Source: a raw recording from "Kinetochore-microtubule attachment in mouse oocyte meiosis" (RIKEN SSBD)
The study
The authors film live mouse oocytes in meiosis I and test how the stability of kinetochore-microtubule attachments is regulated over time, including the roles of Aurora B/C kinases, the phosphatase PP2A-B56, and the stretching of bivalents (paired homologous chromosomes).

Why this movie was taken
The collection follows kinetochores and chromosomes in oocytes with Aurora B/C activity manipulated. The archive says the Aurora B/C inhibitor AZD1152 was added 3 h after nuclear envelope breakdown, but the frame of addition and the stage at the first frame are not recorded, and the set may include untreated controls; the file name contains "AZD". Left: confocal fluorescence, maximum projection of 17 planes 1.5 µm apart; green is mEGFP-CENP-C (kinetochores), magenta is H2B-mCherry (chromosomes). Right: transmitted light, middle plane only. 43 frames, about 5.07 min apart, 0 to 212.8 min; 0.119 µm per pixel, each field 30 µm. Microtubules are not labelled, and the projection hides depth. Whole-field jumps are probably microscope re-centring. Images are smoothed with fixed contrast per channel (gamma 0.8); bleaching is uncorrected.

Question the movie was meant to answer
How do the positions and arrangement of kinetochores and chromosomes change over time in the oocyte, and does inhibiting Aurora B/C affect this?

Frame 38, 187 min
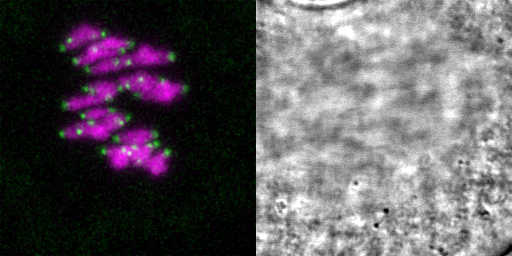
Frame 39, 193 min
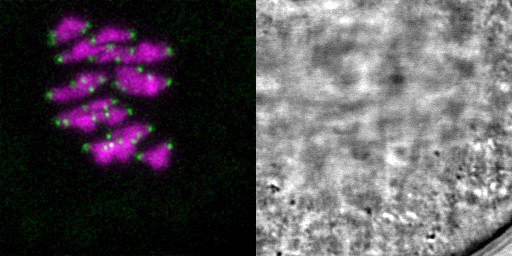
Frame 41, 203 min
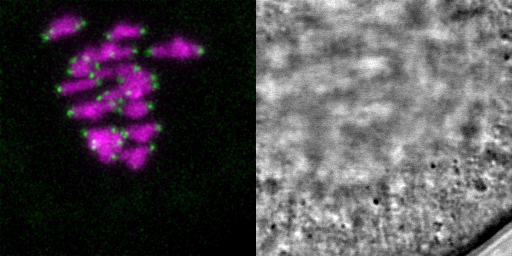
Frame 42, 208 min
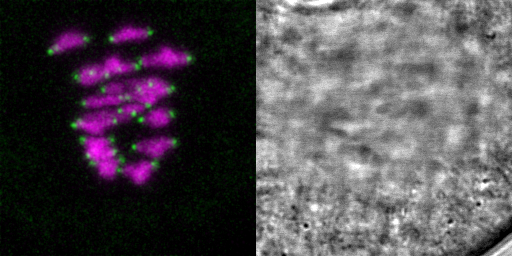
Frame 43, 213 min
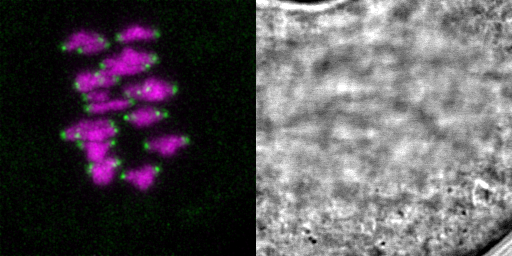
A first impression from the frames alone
Two bi-oriented-looking bivalents leave the belt in opposite directions and return. From 193 to 198 min the right-hand bivalent moves out by 2-3 µm while the uppermost one shifts to the other side. By 208-213 min both have returned toward the belt. Both keep CENP-C at opposite ends, and the right-hand foci stay about 6 µm apart until overlap. Tilt of a ring about the stack's long axis should offset near and far members most in mid-belt and least at its ends, yet these shifts occur at an end, so individual sliding is favoured. Large reversible excursions may be possible without losing two-sided pull.

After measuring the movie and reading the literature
One chromosome pair slides out and returns
In a mouse egg cell about three hours into its first division, one of seven tracked chromosome pairs slid a few micrometres off the central belt and came back within about 20 minutes, with its two ends still far apart; this looks like known chromosome movement before final alignment.

First, what could not be tested or came out against the claim. Whether two-sided pull persists cannot be tested, because microtubules are unlabelled and 5 min is long enough for an attachment to be lost and remade. Depth is hidden. Only 1 of the 2 named bivalents makes the claimed move.

Late in this recording the bivalents form a loose belt, most of them stretched along the spindle with a CENP-C focus at either end. The upper right one really leaves. Its centre goes from 4.7 to 7.0 um from the chromosome centroid between 193 and 203 min and is at 1.1 um by 213 min. Distances between bivalents show the same, so drift is excluded. Its end foci stay apart, at 4.4 to 6.3 um rather than a steady 6 um.

The uppermost left bivalent moves 1.2-1.8 um, is still furthest out at 208 min, and at 193-198 min moves no more than its neighbour. No coordinated opposite excursion is shown.

Could the projection have produced this? The belt visibly opens into a ring, and the reader's reason for dismissing tilt does not hold for the right-hand bivalent, which may be deep. So I fitted a rigid 3D body with realistic limits. Over frames 39-43 the residual is 0.47 um per coordinate, against 0.10-0.23 in matched synthetic rigid sets. It falls to 0.19 when the right-hand bivalent is left out, the largest fall of any. The right-hand bivalent thus moves on its own while the other four, including the upper left one, can be explained by re-orientation. Against this, the seven-bivalent fit over frames 40-43 stays at 0.32 without it, and hand linking may add error.

One similar event occurs in 1 of 3 other movies (2_L18, frames 2-6, one frame missing). In 2_L4 bivalents stay off the line while the ring is open, without a clear quick return. The fourth movie is not testable.

Judged by loss of the nucleolus, the event is about 160-180 min after envelope breakdown, at or before drug addition, so it is probably uninhibited (inference).

The nearest opened paper gives about 3.5 um as the maximum distance from the equator at meiosis I metaphase and describes wobbling before alignment in meiosis II. Another calls this stage highly dynamic, before low-amplitude oscillation. What is left is one larger, earlier example. The source paper and the tracking studies most likely to plot this could not be read. It is a modest new case of a known kind of movement.

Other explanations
1. Tilt or roll of the whole belt. For: transverse spread rises from 2.7 to 3.7 um between frames 37 and 40-41, a hole opens at the bottom in frames 42-43, and the set without R fits almost rigidly over 39-43. The reader's argument that this is 'an end' fails for R, which lies about 5 um above a centre of half-length about 8 um and could be about 6 um deep (inference). Against as sole cause of R: a check residuals. About 15% as sole cause of R; about 65% as main cause of U's shift.
2. Loss or turnover of one attachment, with R pulled toward one pole. For: the abstract says Aurora B/C destabilises correct attachments. Against: focus separation does not fall below its starting range and rises from 4.4 to 6.3 um. About 20%; compatible with individual sliding, so it is not exclusive with the best explanation. Cannot be tested at 5 min.
3. Mis-linked or overlapping bivalents in frame 43 or 38-39. Against: R is isolated in frames 40-42, and the return from frame 41 to 42 (-2.0 um) does not need frame 43. About 10%.
4. Drift or re-centring. Excluded by inter-bivalent distances; under 2%.
5. AZD1152 effect. About 5%, given the timing.

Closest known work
NEAREST OPENED: PMC6680117 (passages read). It tracks meiosis II in mouse eggs, describes chromosomes wobbling perpendicular to the equator before stable alignment, and tabulates mouse meiosis I values from Kitajima 2011: congression about 4 h, maximum centromere distance from the equator about 3.5 um on the metaphase plate, and a speed I read from a truncated table row as 0.19 +/- 0.05 um/min. Same: reversible movement along the spindle axis before alignment. What is left as new: one larger, faster pre-metaphase meiosis I example (7.7-7.9 um from a fitted belt line in projection, moving steps 0.4-1.0 um/min) with foci at both ends.

PMC3816256 (passages read): chromosome invasion and biorientation is highly dynamic, then low-amplitude oscillation at the plate. Same stage and movement; no single-bivalent amplitude in the passages read.

PMC12457643 (passages read): cites Takenouchi 2024 that oscillations are more pronounced in the inner equator of oocytes. Whether R is inner or outer cannot be told.

PMC7363986 (passages read): summarises the AZD experiment; no excursions in those passages.

PMC4742958 (abstract only): mitotic chromosome oscillation; different system.

Not available: Kitajima 2011, Yoshida 2015, Takenouchi 2024, the likeliest places for such movement to be plotted.

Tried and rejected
Unrestricted rigid fit: absurd 60-100 deg rotations, so limits were set and matched synthetic controls and leave-one-out fits run. These overturned my earlier reading that frames 39-41 fit a tilt nearly to noise: 0.24 um is above every synthetic control, and 0.09 without R. Transmitted light gives no spindle axis or depth. The automated off-belt count uses one straight line and counts members of an opened ring as displaced, so it is not a rate. 2_L4 frames 17-32 were checked as a repeat and not accepted. One paper id opened in error was irrelevant.

